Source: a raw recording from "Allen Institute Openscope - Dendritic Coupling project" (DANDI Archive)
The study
The authors image two depths of a visual cortical area at once with a dual-beam two-photon mesoscope, in awake head-fixed mice free to run on a wheel. They ask whether coupling between apical dendrites and somata depends on how well visual input matches predictions. Mice were habituated to Gabor sequences and natural movies, whose patterns were violated in later sessions.

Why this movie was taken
It is one excerpt of many recordings, not chosen for what it shows. Female mouse 698808 (Rbp4-Cre;Camk2a-tTA;Ai93, 114 days), anteromedial visual area; GCaMP6f in layer 5 pyramidal neurons brightens when calcium rises. Left: nominal 19 µm, aimed at apical dendrites. Right: nominal 331 µm, aimed at cell bodies. Contrast is fixed but set separately per panel (gamma 0.7); bright cells can ghost at the same spot in the other panel. Motion-corrected and denoised by the authors; 3 raw frames (9.5 Hz) averaged per frame, about 0.3 s each, 0 to 50.12 s. Scale not recorded; the picture may be rotated or mirrored. Movies, with 1 s blanks between: 'worms' forward then reversed 0.8-9.8 s; 'Touch of Evil' reversed 10.8-19.8 s; 'Touch of Evil' reversed then forward 20.8-29.8 s; 'worms' reversed then forward 30.8-39.8 s; 'Touch of Evil' forward then reversed 40.8-49.8 s. Recorded mean running speed is 0 cm/s throughout.

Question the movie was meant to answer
How does calcium activity in the dendritic and somatic planes behave during forward and reversed movie playback?

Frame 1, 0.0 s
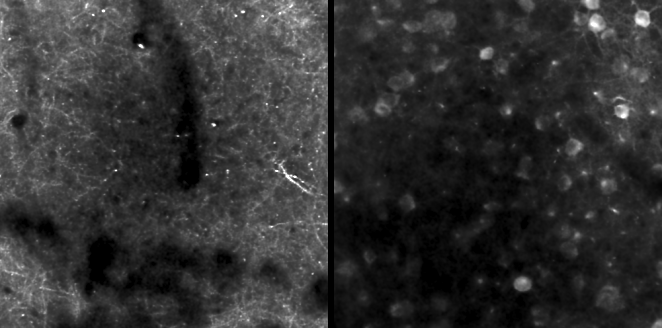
Layer 5 pyramidal neurons of the anteromedial visual area are caught here at both ends: their apical tufts branch near the brain surface, and their cell bodies lie deeper. From other work, tufts in layer 1 receive much long-range and feedback input, while basal dendrites near the soma receive more local and feedforward drive. Back-propagating spikes and dendritic calcium spikes can link the two compartments, and GCaMP6f reports either as brightening over hundreds of milliseconds. Forward and reversed clips will probe whether the compartments respond together when familiar motion is replayed against its expected order.

At this moment the first clip has not started and the mouse is still, so any activity is ongoing rather than evoked by the clip. In the superficial plane a dense mesh of fine processes glows weakly, interrupted by dark blood vessels that contain no indicator, while one short cluster of branches stands out, probably a tuft segment already high in calcium. In the deep plane, several somata are bright and others are dim rings, because the indicator is largely kept out of the nucleus. A single frame cannot separate high calcium from strong expression, and nothing here shows that the bright branches belong to any soma in view.

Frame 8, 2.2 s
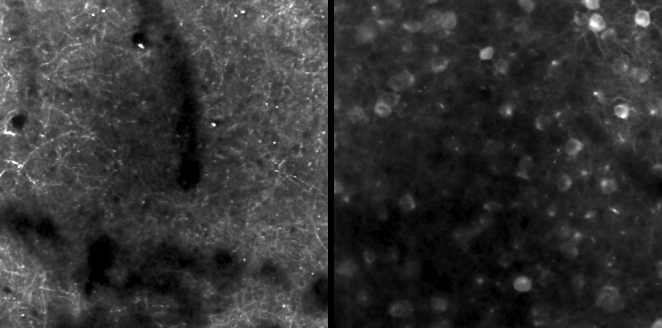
Calcium now rises across a set of apical tuft branches that was quiet when the clip began. Beside the small round vessel, one long curved branch brightens faintly at 1.9 s. By 2.2 s it is clearly lit, along with thicker, forking segments and another process farther off. Near-simultaneous onset suggests a tuft-wide event, probably a dendritic calcium spike or a burst of back-propagating spikes in one neuron, although branches of several cells could be involved. The diffuse mesh brightens in the same frames, by about 8% in the tuft plane and 11% in the deep plane, so this local event rides on a field-wide rise in neuropil signal. It comes about 1.4 s into forward "worms", but a single occurrence cannot show that the clip caused it.

The tuft cluster bright at 0.0 s stayed bright at 0.3 s and had largely faded by 0.6 s, before the clip started. This supports a spontaneous calcium transient rather than strong expression. The brightest somata barely change, so their brightness probably reflects expression or a steady baseline. One diffuse, partly out-of-focus deep cell starts to brighten at 2.2 s, but no sharp soma shows a clear matching rise; the parent cell body may lie outside the imaged plane.

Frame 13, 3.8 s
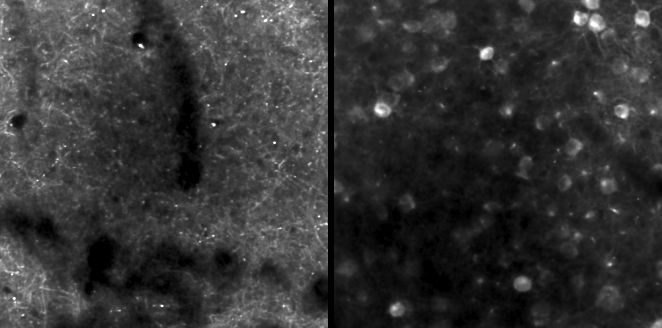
Different layer 5 neurons fire in turn on top of a field-wide rise in diffuse signal. The tuft event at 2.2 s has mostly faded by 2.8 s, as expected for a brief calcium transient, but the same branches brighten again, more weakly, at 3.5 s. At 2.8 s a forked tuft branch and a second process brighten in another part of the superficial plane, just as one soma beside the bright deep cluster rises sharply. The soma does leave a faint round ghost in the superficial plane, but the branch lies apart from it and differs in shape. The two may be one neuron, firing spikes that back-propagate or accompany a dendritic spike, but no connecting trunk is traced. The branches dim by 3.5 s, while the soma peaks near 3.2 s and is still raised at 3.8 s; calcium often clears faster from thin dendrites.

By 3.8 s two widely separated somata brighten abruptly, probably from spike bursts, without a clear tuft partner. A third has climbed gradually, so its brightness is not just steady baseline.

The diffuse mesh stays about 7 to 12% above baseline in both planes through these events. Such shared neuropil signal probably reflects many unresolved processes being active, perhaps with a change in brain state; in mouse V1, stimulus-independent neuropil fluctuations are coherent across the cortical surface (PMC5519560). All this falls within forward "worms", but one pass cannot show tuning.

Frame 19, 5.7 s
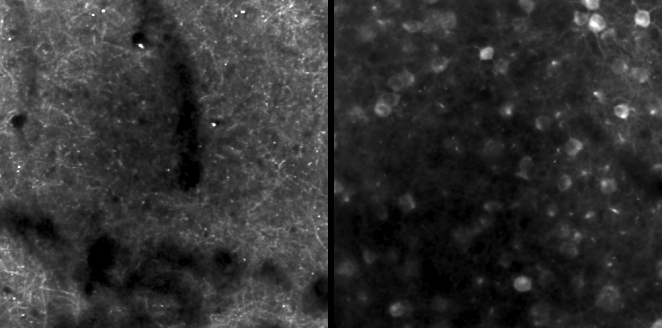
The active layer 5 somata are now recovering, together with the diffuse signal around them. Of the two widely separated cells that brightened near 3.8 s, the ring-shaped one stays high to 4.1 s and then falls to a dim ring by about 5.4 s. The other peaks near 4.1 s and also fades by about 5 s. This decay of roughly a second fits a brief spike burst, after which pumps and exchangers clear calcium and GCaMP6f releases it. The soma beside the bright deep cluster also dims, while the one that had climbed gradually declines more slowly, perhaps because it kept firing at a low rate.

One irregular soma and a compact process near it brighten briefly at 4.1 s and subside by 4.4 s; that process had already flared at 2.5 s, so the two need not belong to one cell. No tuft branch shows a comparable event, so these somatic transients lack a visible dendritic partner, though their tufts may lie out of plane.

The diffuse mesh peaks at 4.1 to 4.4 s, about 10% above baseline in the tuft plane and 15% in the deep plane, and is within about 5% by 5.7 s. This is a field-wide episode rather than the firing of a few cells, and an arousal fluctuation is one possible source.

If the clip halves are equal, playback reversed near 5.3 s. The decline of both somata and diffuse signal began earlier, so reversal did not cause it, and no response is evident by 5.7 s.

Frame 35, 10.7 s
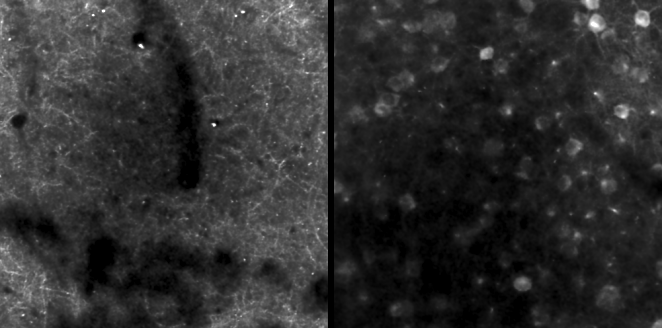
A brief burst of activity involves both compartments early in the probable reversed half of "worms", then the network quietens. At 6.3 s, short tuft branches on both sides of the large vessel light up, and two neighbouring puncta, probably dendrites crossing the plane, intensify. In the same frame a previously inconspicuous soma near the deep field's edge rises about fivefold, while a diffuse cell nearer the centre also brightens. One of the lit tuft segments lies almost directly above the edge soma, yet is small and offset, so it could be that cell's own dendrite. The branches had begun to rise at 6.0 s, when the soma had barely changed, and have largely faded by 6.6 s. The edge soma takes until about 8.2 s to recover and rises again slightly at 7.3 s, as does the diffuse cell, in step with a modest diffuse rise. The shared onset suggests one neuron or shared input to several cells; no trunk is traced.

If playback is mirrored, the image shown at 2.2 s returns near 8.4 s, yet the earlier tuft pattern is not evident at 8.2 or 9.1 s. One pass cannot distinguish sequence dependence from response variability. At 10.1 s, about 0.3 s after the clip ended, a few thin tuft segments and one deep punctum brighten for a frame or two. That is a local event rather than a population response to offset.

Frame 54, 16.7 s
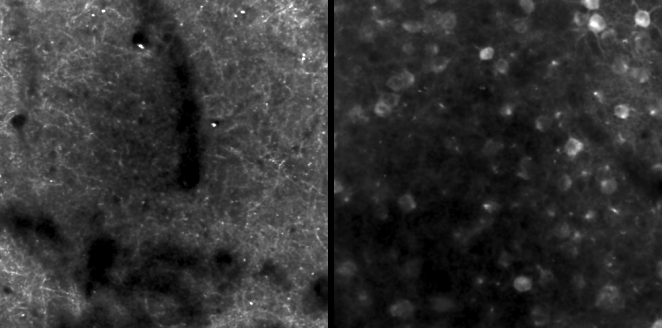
One tuft and a compact deep spot fire together twice during reversed "Touch of Evil", in the clearest tuft-trunk pairing so far. A star-shaped set of branches lateral to the large vessel, with separate segments elsewhere in the superficial plane, flares at 12.0 s, dims by 12.6 s and flares again at 13.6 s. In the deep plane a small spot beside an angular soma triples in brightness at 12.0 s, falls, and peaks again at 13.6 s. The spot is too small for a soma and the branches do not copy its shape, so it is probably the tuft's apical trunk in cross-section, carrying two bursts or dendritic spikes from a deeper neuron. No connection is traced. The first event comes about a second after clip onset and the second does not, so onset alone cannot explain them.

The somata keep different time. One compact soma peaks at 14.8 s and falls back by 15.8 s, probably after a short spike burst. The angular soma rises at 16.7 s, when two puncta also light up near the edge of the superficial plane, probably dendrites crossing it. They are laterally displaced from this soma, so simultaneity alone cannot make them partners. From 16.4 s the diffuse mesh brightens too, reaching about 5% above baseline in the tuft plane and 9% in the deep plane by 16.7 s. No direction change is scheduled within this clip, so neither the somatic rises nor this field-wide one marks a playback switch.

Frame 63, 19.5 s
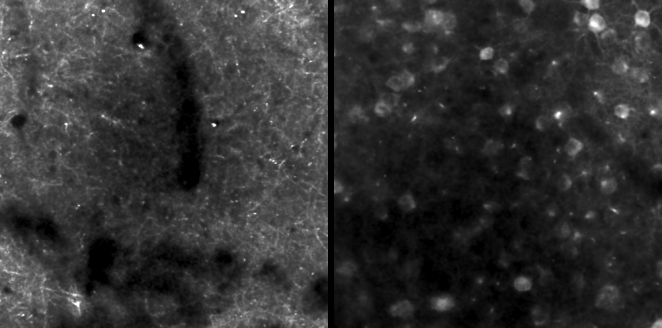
Several tuft, trunk and somatic signals rise almost together late in reversed "Touch of Evil", within a field-wide lift in diffuse signal. That lift, present since about 16.4 s, reaches 7% in the tuft plane and 9% in the deep plane near 17.3 s and has not fully subsided at 19.5 s. The angular soma and the two superficial puncta of 16.7 s subside by about 17.7 s. A forked tuft segment near the field's edge starts to brighten at 18.3 s, with a thin process beside it, becomes bright by 18.9 s and is bright again at 19.5 s.

In the deep plane, one soma jumps by 18.6 s and is fading at 19.5 s. A compact spot starts at 18.3 s in step with the forked segment, peaks at 18.9 s and stays high to 19.5 s. It is too small for a typical soma, so it is probably an apical trunk cut in cross-section, whose own soma lies deeper, and its time course follows the fork closely. Another, previously inconspicuous soma is strong only from 18.9 s. It lies laterally closer to the fork, offset and differently shaped, so ghosting is unlikely. Timing favours the spot as the fork's partner and position favours the soma; no process links either.

No switch of playback direction is scheduled here, so this shared rise is not a response to reversal.

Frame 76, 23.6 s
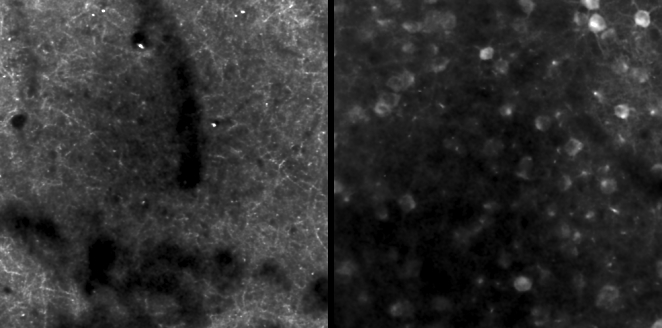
The cells that were active late in the previous clip now recover, together with the diffuse signal, and a few other cells fire early in the next. The forked tuft segment is back in the background mesh by 20.2 s, and its trunk-like deep spot has nearly faded by then, so the two also decay together. The laterally close soma keeps a faint glow until about 20.8 s. Slower calcium clearance in a cell body could explain that lag, so it leaves open which of the two owns the tuft. The diffuse mesh drops from a few per cent above baseline at 19.5 s to slightly below it by 20.2 s. The clip ended near 19.8 s, but several signals were already falling, so offset need not have silenced them.

Reversed "Touch of Evil" starts at 20.8 s with no population-wide onset response. By 22.4 s a small ring-shaped soma, dim at 21.4 s, brightens. It stays raised at 23.0 s and is nearly back to baseline at 23.6 s, probably after a short spike burst. Tuft branches near the far edge of the superficial plane also brighten modestly at 22.4 s and soon fade. They lie far from this soma laterally, so they are more likely another neuron's. The reversal is not expected until about 25.3 s, if the halves are equal.

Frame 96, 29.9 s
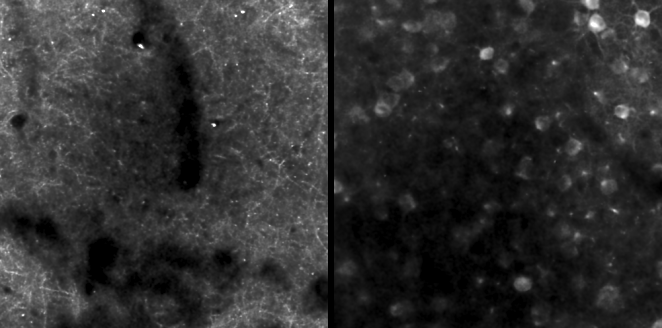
The layer 5 network is mostly quiet through the rest of this "Touch of Evil" clip, with no population response near the reversed-to-forward switch expected around 25.3 s, but isolated cells still fire strongly. One ring-shaped soma brightens at 24.6 s and is dimmer again by 25.8 s, so that rise came before the switch. A diffuse soma brightens at 25.8 s and is back near its earlier level by 26.8 s. This could follow the switch, but one weak transient in one cell fits ongoing firing equally well. Its blurred outline suggests a cell partly above or below the imaged plane.

The largest event comes at 28.4 s, when a soma at the deep field's edge triples in brightness within one frame and then decays over about two seconds, as expected after a spike burst. A few short tuft branches brighten modestly at 28.4 to 28.7 s, far from it laterally, so they are probably another neuron's. At 29.3 to 29.6 s one of the bright deep somata rises as well, with a brief diffuse lift of about 4% in the tuft plane and 6% in the deep plane. Both come three seconds or more after the expected switch and before the clip ended.

Most of the tuft mesh shows no branch-wide event. A forked branch and a long thin process stay visible almost unchanged, which points to expression or resting calcium rather than sustained dendritic spiking. The clip ended just before 29.9 s, too recently for GCaMP6f to reveal an offset response.

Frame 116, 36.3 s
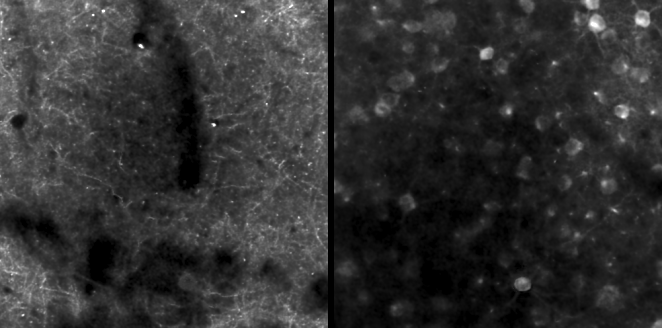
A local group of apical tuft branches fires briefly in the probable reversed half of "worms", while the somata show only isolated transients. Before it, at 31.2 s, a compact deep spot brightens for one frame with no tuft partner, and at 32.5 s one small soma nearly doubles. In layer 5 cells of V1, about 40% of somatic events fade before reaching the tuft (PMC6974354), so deep events without a tuft partner are expected. Several short segments between the small round vessel and the field's edge are bright at 34.0 s, ordinary at 33.1 s and back in the mesh by 34.7 s. This is probably one dendritic or back-propagating spike event in a single tuft, or shared input to neighbouring tufts. No soma has a clearly matching transient, and the event precedes the switch expected near 35.3 s.

By 36.3 s a long thin process and a fine neighbouring branch stand out. In the deep plane, one soma rises slightly at 33.7 s, then dims at its centre to a ring while faint basal dendrites appear. Over the same seconds a faint disc at its position in the superficial plane brightens, so it does not follow the soma as a plain ghost should. Because the authors' denoising blends roughly 3 s on either side of each frame, these faint, slowly growing structures cannot be dated to this moment, and I would not call them a response to the switch.

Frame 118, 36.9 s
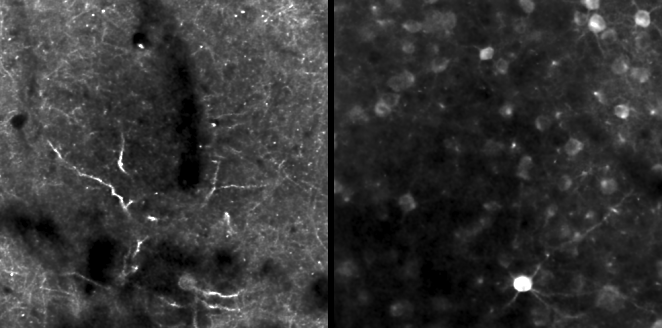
Calcium now surges across both compartments, in the strongest candidate for tuft-soma coupling so far. Widely spaced apical branches on both sides of the large vessel's end brighten together by 36.6 s and intensify by 36.9 s. The soma with basal dendrites rises modestly at 36.6 s, then saturates the display as its dendrites and a long oblique process light up. A spike burst back-propagating through the cell, probably with a tuft calcium spike, would explain this. The branches spread around the soma's lateral position and do not copy its shape; only the round disc looks like ghosting. That disc usefully reports the saturated soma, and at 36.9 s it is still far from full brightness.

The tuft appears to lead by about a frame: it is near full brightness at 36.9 s while the soma's ghost is still climbing. Faster calcium rises in thin dendrites could produce the same order, so no cause follows. A compact deep spot also brightens, perhaps the trunk of a deeper neuron that could own some branches. The diffuse mesh rises too, by about 9% in the tuft plane and 12% in the deep plane, so the surge comes with a field-wide change. The faint disc, dendrites and branches seen up to 36.3 s are probably this surge smeared backward by the denoising, not early calcium. It follows the expected switch by over a second, but one event cannot establish a response.

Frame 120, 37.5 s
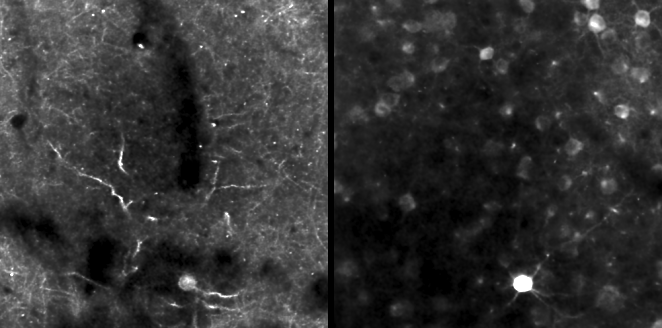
The surge now separates by compartment: the tuft begins to recover while the soma keeps gaining calcium. Apical branches on both sides of the vessel's end hold their brightness to 37.2 s and dim slightly but together by 37.5 s, with no new branches joining. The active soma saturates the deep display, but its ghost among the tufts, which is not saturated, brightens steadily from 36.9 to 37.5 s. That makes a plateau unlikely: the cell probably kept firing, or calcium and slow GCaMP6f binding are still building in its larger volume. The soma's long oblique process also weakens by 37.5 s, so thin branches in both planes are past their peak first, as their high surface-to-volume ratio predicts.

The compact deep spot peaks at 37.2 s and has lost about half its rise by 37.5 s. That fits a trunk linked to these tufts, but does not show whose it is. Most other somata change little. The diffuse mesh, which rose with the surge in both planes, is already easing, so the strong firing is confined to a few cells within a brief field-wide lift.

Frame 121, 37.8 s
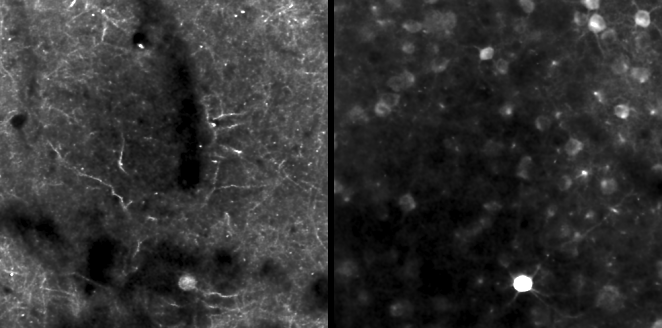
Two further dendritic events start in the same frame as the first tuft recovers. The apical branches that surged from 36.6 s dim further and together. Meanwhile several short branches beside the large vessel, only faint at 37.5 s, brighten clearly, and so does a branch cluster beside the round vessel at that vessel's other end. Neighbouring branches moving in opposite directions argue against a brightness or focus change across the plane, and suggest other neurons' tufts, or other groups of branches receiving their own input. Their common onset hints that the two share a drive.

A compact deep spot lights up at the same time, laterally close to the vessel-side branches. It is too small for a soma, so it is probably an apical trunk in cross-section, carrying a back-propagating burst or dendritic spike between this tuft and a deeper soma. Its timing and place make a good match, but no connection is traced. The other cluster has only a slight rise beneath it so far.

The first soma still saturates the display, but its ghost has begun to dim, by roughly a tenth, and its basal dendrites weaken clearly. Its calcium is therefore just past its peak, one frame or two behind its candidate tuft.

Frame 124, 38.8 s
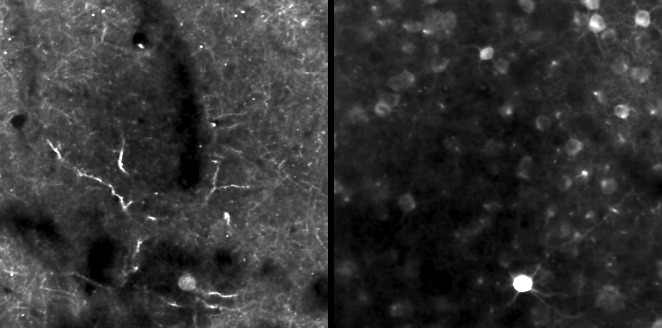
The first tuft fires again, and its candidate soma fires with it. The tuft's branches on both sides of the large vessel's end dim to 38.1 s, then brighten together by 38.5 s and more strongly by 38.8 s. The soma still saturates the display, but its unsaturated ghost drops by about 40% from its 37.5 s peak, stays low to 38.5 s and rises again by 38.8 s, while its basal dendrites and oblique process also weaken and brighten again. A repeated rise in tuft, soma and basal dendrites favours one neuron firing two bursts, rather than a local dendritic spike or chance co-activity. The soma trails the tuft by about a frame, as expected from slower kinetics in cell bodies (PMC6974354). The compact spot that flared with the first surge does not brighten again, so it is a weaker partner for this tuft than the soma.

The second tuft, beside the vessel, peaks at 38.1 s and has largely faded by 38.8 s. Its matching compact deep spot also peaks and falls, slightly later, which strengthens the trunk interpretation. The branch cluster near the round vessel peaks at 38.1 s too, with a deep spot laterally close to it that stays bright to 38.5 s, probably another tuft-trunk pair; their shapes and positions differ too much for ghosting. So individual neurons burst repeatedly and partly in step, rather than the whole population responding alike.

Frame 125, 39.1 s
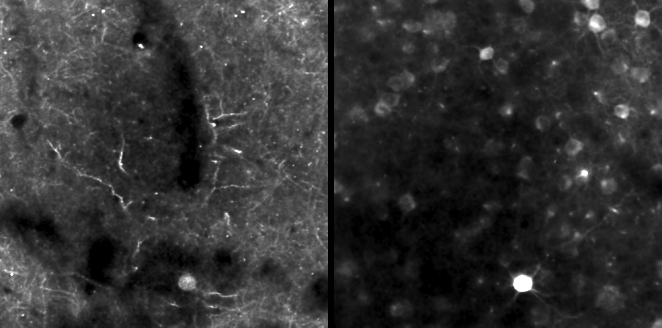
The second tuft now fires again while the first recovers. Beside the large vessel, the short branches that had largely faded by 38.8 s brighten together at 39.1 s, including a curved segment along the vessel edge and a nearby oblique one. The compact deep spot laterally close to them brightens in the same frame. This second joint rise, about a second after the 38.1 s peak, strengthens the case that the spot is this tuft's trunk in cross-section, carrying repeated bursts or dendritic spikes, although its soma remains out of view.

The first tuft's widely spaced branches dim together within one frame, so its second event was brief. Its candidate soma still saturates the display and its ghost hardly changes, which fits slower clearance from a large cell body or continued firing. The two tufts again move in opposite directions, as separately driven neurons would. "Worms" is still playing, so clip offset cannot explain this.

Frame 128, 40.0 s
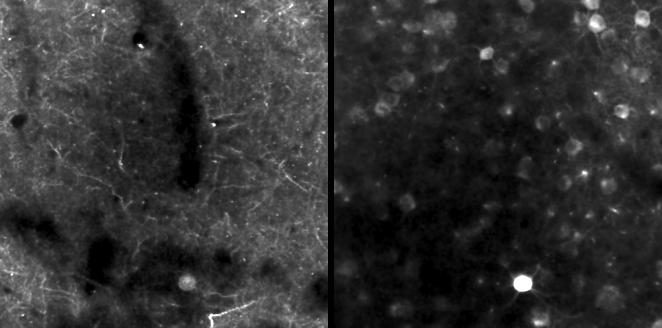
A third, much sharper tuft-soma pairing appears just as both earlier tufts recover. At 40.0 s a thick, forked apical branch lights up at the edge of the superficial plane, and in the same frame a soma brightens at the matching edge of the deep plane. This is the edge soma that fired at 6.3 s, when a short tuft segment at the bend of the same branch also lit, so the pair has now been co-active twice. The branch is long and angular while the soma is rounded, and other equally bright branches leave almost no trace in the deep plane, so ghosting does not explain the pair. This is probably one neuron firing a burst that invades its apical dendrite, perhaps with a dendritic spike, but no trunk joins the two and their order is not resolved.

The second tuft brightens to a peak at 39.4 s, then fades with its compact deep spot by 40.0 s, so that pair has now risen and fallen together twice. The first tuft also keeps dimming. Its candidate soma stays saturated, but its ghost, after climbing to about 39.4 s, falls clearly at 40.0 s, so its calcium is now clearing.

"Worms" ended near 39.8 s, so the new event follows clip offset closely, but one cell responding once here could equally be spontaneous.

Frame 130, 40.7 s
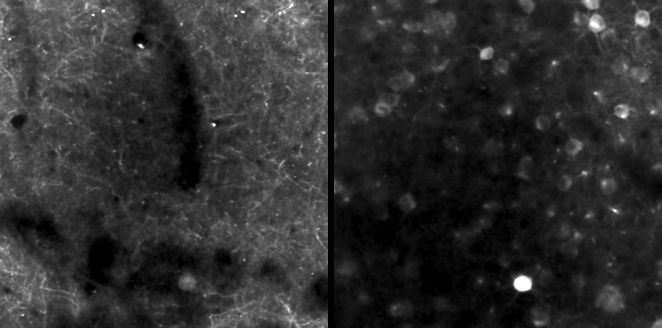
The layer 5 network is recovering during the blank, before forward "Touch of Evil" begins. The thick, forked apical branch that flared at 40.0 s dims by 40.3 s and is back in the mesh by 40.7 s, so its event was brief. Its candidate soma holds its brightness at 40.3 s, when the branch is already dimming, and falls by 40.7 s to a faint round cell. That small lag fits slower clearance in a cell body and supports a real somatic burst rather than a ghost of the branch.

The saturated soma is now losing calcium: its ghost dims at each step and its basal dendrites weaken, which suggests firing has slowed or stopped and clearance dominates. The first two tufts continue to fade, as does the second's trunk-like spot.

The diffuse mesh also falls in both planes, to about 5% below baseline by 40.7 s, close to 10% lower than just before "worms" ended. Because the bursting cells recover at the same time, this cannot be assigned to clip offset.

One elongated deep spot instead brightens by 40.3 s and is brighter still at 40.7 s, probably another dendrite or trunk firing independently, with no clear tuft partner.

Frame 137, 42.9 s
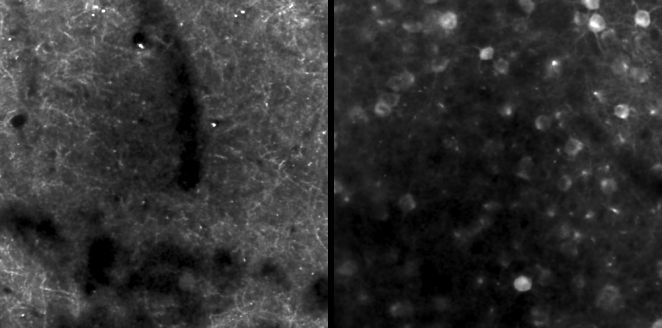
The strongly active soma is clearing its calcium load, while forward "Touch of Evil" begins with only isolated firing. That soma drops out of display saturation by about 41.6 s and keeps dimming to 42.9 s, with its ghost and basal dendrites fading too. This slow, smooth decline fits extrusion and buffering after a large spike load in a big cell body, with no sign of a fresh burst at clip onset.

A diffuse soma beside it brightens at 41.6 s and is already weaker by 42.2 s, probably a short burst in a cell slightly out of plane. By 42.6 s a thin tuft process brightens at the superficial field's edge, then dims. At 42.9 s a previously dim, mottled soma rises abruptly, together with a distant compact spot, probably a trunk. The process lies far laterally from that soma and nearer the spot, so a tuft-trunk pair is possible but untraced. These staggered events, 0.8 to 2.1 s after clip onset, show no population response.

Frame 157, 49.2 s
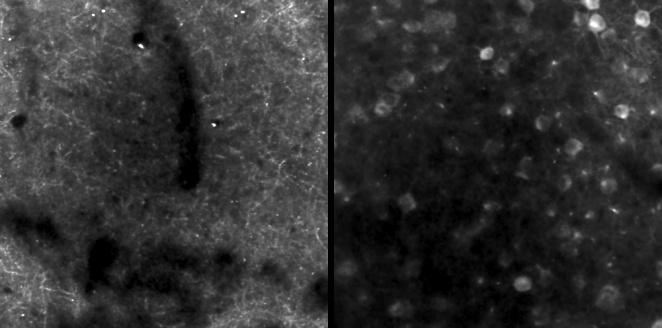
The layer 5 network settles toward baseline through most of "Touch of Evil", with brief events in single cells but no population response around the forward-to-reversed switch expected near 45.3 s. The mottled soma and distant compact spot that flared at 42.9 s have both largely fallen by 43.8 s, as expected after brief bursts. Their shared timing does not join them, since they lie far apart and no connecting process is traced. Another large soma roughly triples by 43.5 s and is nearly recovered by 44.1 s.

A few tuft segments in one corner of the superficial plane then brighten together at 44.1 to 44.8 s. At 44.8 s the elongated deep spot that rose at 40.3 s flares again, more strongly. It lies far from those segments laterally, so it is probably a separate dendrite or trunk firing repeatedly. Both events begin before the expected switch, so the switch did not start them.

The soma that fired so strongly in "worms" keeps dimming until about 46 s, then changes little, and its ghost among the tufts is barely evident from 43.8 s. Its large calcium load has probably mostly been cleared, with no fresh burst.

One angular soma brightens modestly at 47.0 s and is dimmer by 48.2 s, probably after a few spikes. It follows the expected switch by under two seconds, but one weak transient could be spontaneous, and no tuft branch brightens with it.

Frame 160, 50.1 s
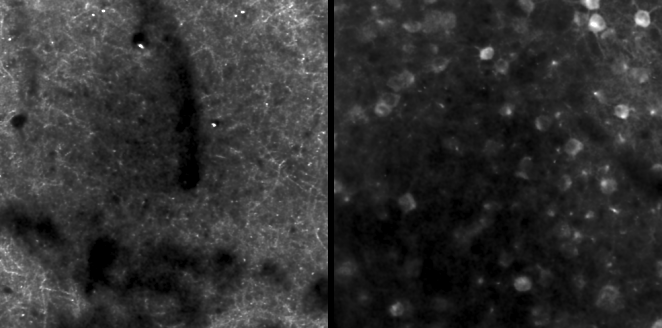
Separate layer 5 neurons fire briefly as reversed "Touch of Evil" ends, and the recording closes with no population-wide offset response. One round soma jumps at 49.5 s, dims at 49.8 s and is nearly back to its earlier level by 50.1 s, as expected after a brief spike burst. The rise is strongest in a compact spot at the soma's edge, probably the base of its apical dendrite or a deeper neuron's trunk passing beside it. An angular soma brightens in the same frame, holds to 49.8 s and then falls. A third, distant soma peaks at 49.8 s and is already fading.

The deep plane's diffuse signal lifts by about 7% at 49.5 s and the tuft plane's by only about 2%. This lift and all three somatic rises begin before the clip's end near 49.8 s, so none is an offset response. No tuft branch brightens with them, so no dendritic partner is visible. Across the movie, tufts and somata are active sparsely, sometimes together, but one pass of each playback order cannot establish direction- or violation-dependent coupling.

